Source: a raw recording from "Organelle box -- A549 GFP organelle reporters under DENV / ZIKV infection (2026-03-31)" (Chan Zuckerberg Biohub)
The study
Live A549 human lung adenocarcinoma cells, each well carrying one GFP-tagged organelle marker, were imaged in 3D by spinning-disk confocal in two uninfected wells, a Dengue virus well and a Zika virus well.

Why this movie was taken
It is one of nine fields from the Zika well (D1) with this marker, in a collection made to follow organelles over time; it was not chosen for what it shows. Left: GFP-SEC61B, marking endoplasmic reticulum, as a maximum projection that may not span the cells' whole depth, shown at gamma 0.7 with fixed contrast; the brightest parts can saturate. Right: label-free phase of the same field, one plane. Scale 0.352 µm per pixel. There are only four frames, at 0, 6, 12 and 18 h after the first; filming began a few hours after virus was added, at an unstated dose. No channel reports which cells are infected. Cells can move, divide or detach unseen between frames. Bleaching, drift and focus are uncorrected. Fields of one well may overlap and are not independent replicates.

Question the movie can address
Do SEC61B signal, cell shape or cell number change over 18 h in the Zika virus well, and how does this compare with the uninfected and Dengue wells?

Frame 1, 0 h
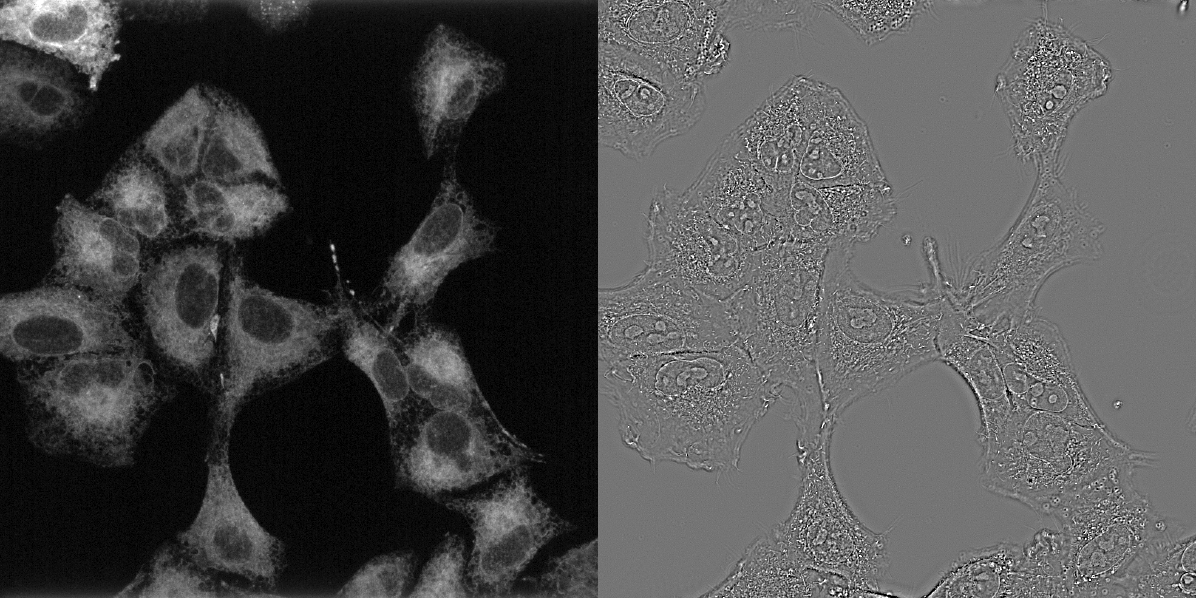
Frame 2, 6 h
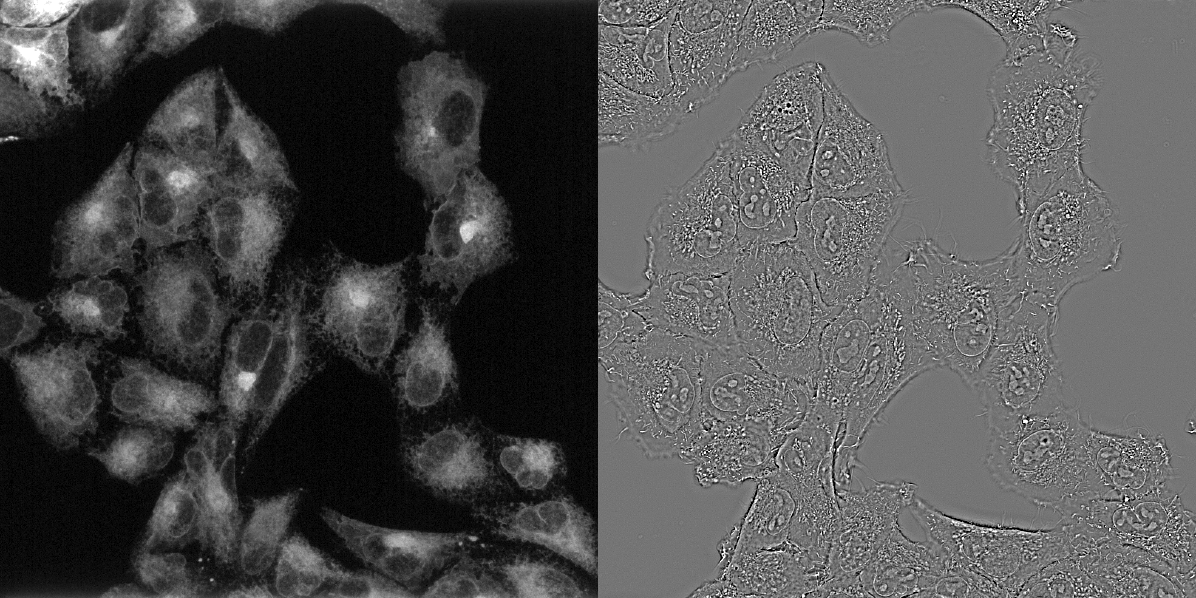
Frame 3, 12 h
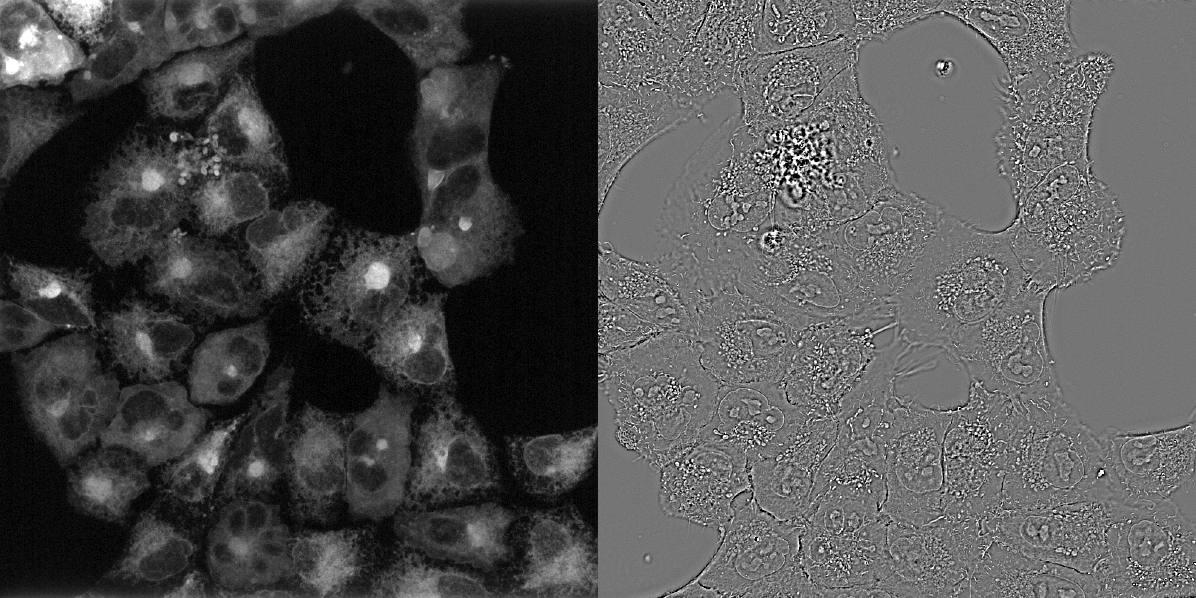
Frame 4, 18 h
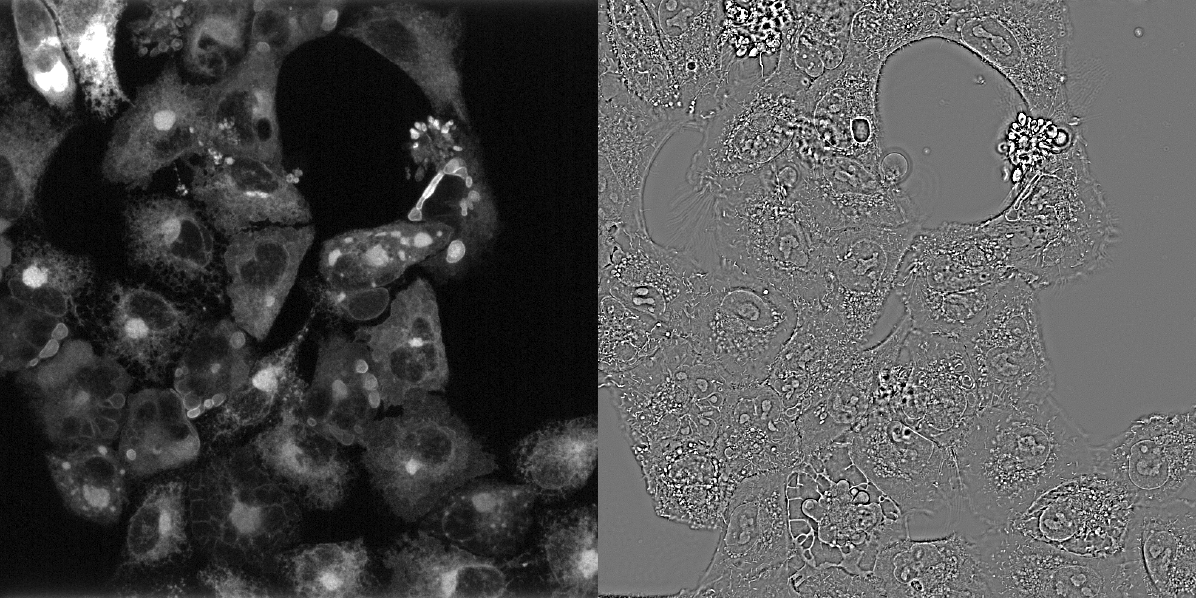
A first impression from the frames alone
Cells seem to fall into two ER states: lacy network with a large mass, or smooth signal with only small bodies. At 12 and 18 h the brightest and largest SEC61B masses sit in cells that keep lacy peripheral tubules and a clear nuclear rim. Cells whose signal is smooth to a sharp cell edge mostly hold one or a few small, dimmer bodies. If ER simply drained into the mass, the largest masses should go with the most altered periphery, and here the relation looks reversed. The two states could be successive stages, with the mass dispersing or breaking up as the network converts to sheets or fragments. They could also be alternative outcomes, or infected cells and bystanders responding differently. The pattern is seen by eye; the stage order is inference.

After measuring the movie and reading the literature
Zika-well cells: lacy ER, bigger juxtanuclear ER
In one Zika virus well, cells with a lacy endoplasmic reticulum tend to have a larger bright region of it beside the nucleus than cells with smooth signal, and three followed cells seemed to turn from lacy to smooth, but cells form a continuum and true clumps were not cleanly separated from ordinary reticulum.

The claim has two parts: a relation between a cell's ER texture and the mass beside its nucleus, and two cell states. The second fails. One Gaussian fits texture, and texture with mass signal, better than two, and 11 of 27 seeds in ZIKV_7 have many round bodies instead.

The relation holds only in a narrowed form. By unblinded hand seeding of 51 lacy and 37 smooth cells in three Zika fields, lacy cells had larger bright juxtanuclear ER: medians 58 against 25 µm2 at 12 h and 47.5 against 21 at 18 h in the main field, 63 against 19 and 74 against 13.5 in the others. But the measure also counts ordinary perinuclear ER. A cell without a mass scored 104 µm2, 16 of the 51 lacy seeds had no clear mass, peak brightness did not follow texture in any field, and about 4 of 37 smooth cells overlap the lacy range. Automatic seeds found the correlation in 4 of 12 Zika, 0 of 4 Dengue and 6 of 8 uninfected field-times. It is therefore not specific to infection. Compact peaks are commoner in the infected wells: 21-26 seeds per field at 18 h in four infected fields, against 5 and 0 in two uninfected fields.

I followed five cells, chosen by eye. Three apparently went from lacy to smooth: A and B in the main field and one in ZIKV_4. Only A measurably lost mass while smoothing, from 37.6 to 13.4 µm2; B's score rose, and A's patch texture did not change over that step. One cell stayed lacy with its mass, and one seemed to break into bodies. Across the field, median texture is flat; the smooth tail drops by 12 h in 3 of 3 Zika fields, recovers by 18 h, and overlaps an uninfected field.

So some cells probably change state, but stages, alternative outcomes and ordinary differences in ER density remain open. Infection status, cause and the nature of 'smooth' are untested. Maximum projection could make thick cells look smooth and thin ones lacy; sharp phase in one plane argues only weakly against this, and the z-stacks were unavailable.

Live imaging already shows Zika gathering ER into perinuclear compartments (PMC10754076), and Sec61β marks a dense central ER in fixed cells (PMC7708840). What may be new, late smoothing with a shrinking mass, rests on one cell. The data have no paper. All Zika fields come from one well.

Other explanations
1. Alternative outcomes, not stages (about 20%). For: B and the ZIKV_4 smooth cell had no large compact mass at any sampled time. Against: cell A, 1 cell; a mass could come and go within 6 h.
2. Infected versus bystander (about 5% for lacy-with-mass versus smooth). Against: compact peaks are common in infected and rare in uninfected fields, but I did not test which class carries them. Not testable per cell.
3. Thickness, focus or projection (about 10%). For: maximum projection, thin edges look lacier. Against, weakly: lacy and smooth neighbours share frames, and phase detail is sharp in one plane. The z-stack test could not be run.
4. Ordinary or pre-existing differences in ER density (about 10%). For: the texture-excess correlation is commoner in uninfected fields (6 of 8) than Zika ones (4 of 12), and smooth or dim cells occur there and at 0 h. Against: A and B began reticular.
5. Measurement coupling: half-maximum area counting perinuclear ER in lacy cells, and unblinded scoring (about 10%). For: 16 of 51 lacy seeds had no clear mass; cell A scores 104 µm2 without one. Against, weakly: the overlay of bodies found by local threshold at main 12 h shows larger bodies in many lacy cells, read by eye.

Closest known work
Nearest, PMC10754076 (opened, passages): live SIM of ZIKV-infected cells with an ER marker. ER clusters grow, merge and converge into perinuclear main replication compartments holding about 50% of the ER; >80% of infected cells have them at 32 hpi; RC division 'rarely recorded'. Same: condensation into a juxtanuclear mass over time. Left as possibly new: smoothing of the rest of the ER with a small or shrunken mass, not reported in the passages read, and measured here in one cell only. Their small-to-merged direction is opposite to the apparent break-up in cell C (1 cell).
PMC7708840 (opened, passages): Sec61β-GFP and ERmoxGFP in ZIKV-infected U87 cells, fixed 48 h, dense crescent-shaped central tubular matrix overlapping dsRNA. Same marker and dense central ER; differs in cell, fixed time and no mass-versus-periphery relation in the passages read.
PMC9640912 (opened, passages): live DENV reporter in U2OS; perinuclear ER intensity rises with infection signal. No texture states in the passages read.
Not opened: PMC5915449 (abstract opening), progressive perinuclear ZIKV factory with convoluted membranes; PMC3480448 (abstract opening), tick-borne flavivirus ER expansion; PMC7381349 (abstract opening), organelle reorganisation in ZIKV infection.

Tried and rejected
Automatic body detection: no correlation in 16 infected field-times, 4 of 8 uninfected positive; it also picked nuclear rims, debris and scattered bodies. Automatic cell seeds: 4 of 12 Zika, 0 of 4 Dengue, 6 of 8 uninfected positive, so the correlation is not infection-specific. Mixture models reject two groups. Tracked patches: cell C's 12 h nucleus patch fell on its mass and is discarded; C's patch texture (0.172, 0.401, 0.288) is unreliable for the same hand-placement reason. Nucleus/periphery ratio fell in A (1.01 to 0.50) and B (0.75 to 0.45), giving no sign of free GFP filling the nucleus, but patches are small. Cell A and B outlines at 12 h cover only part of each cell, so their areas are not compared. Not run: compact-mass-only comparison, blinded scoring, hand scoring of uninfected wells, z-stacks.

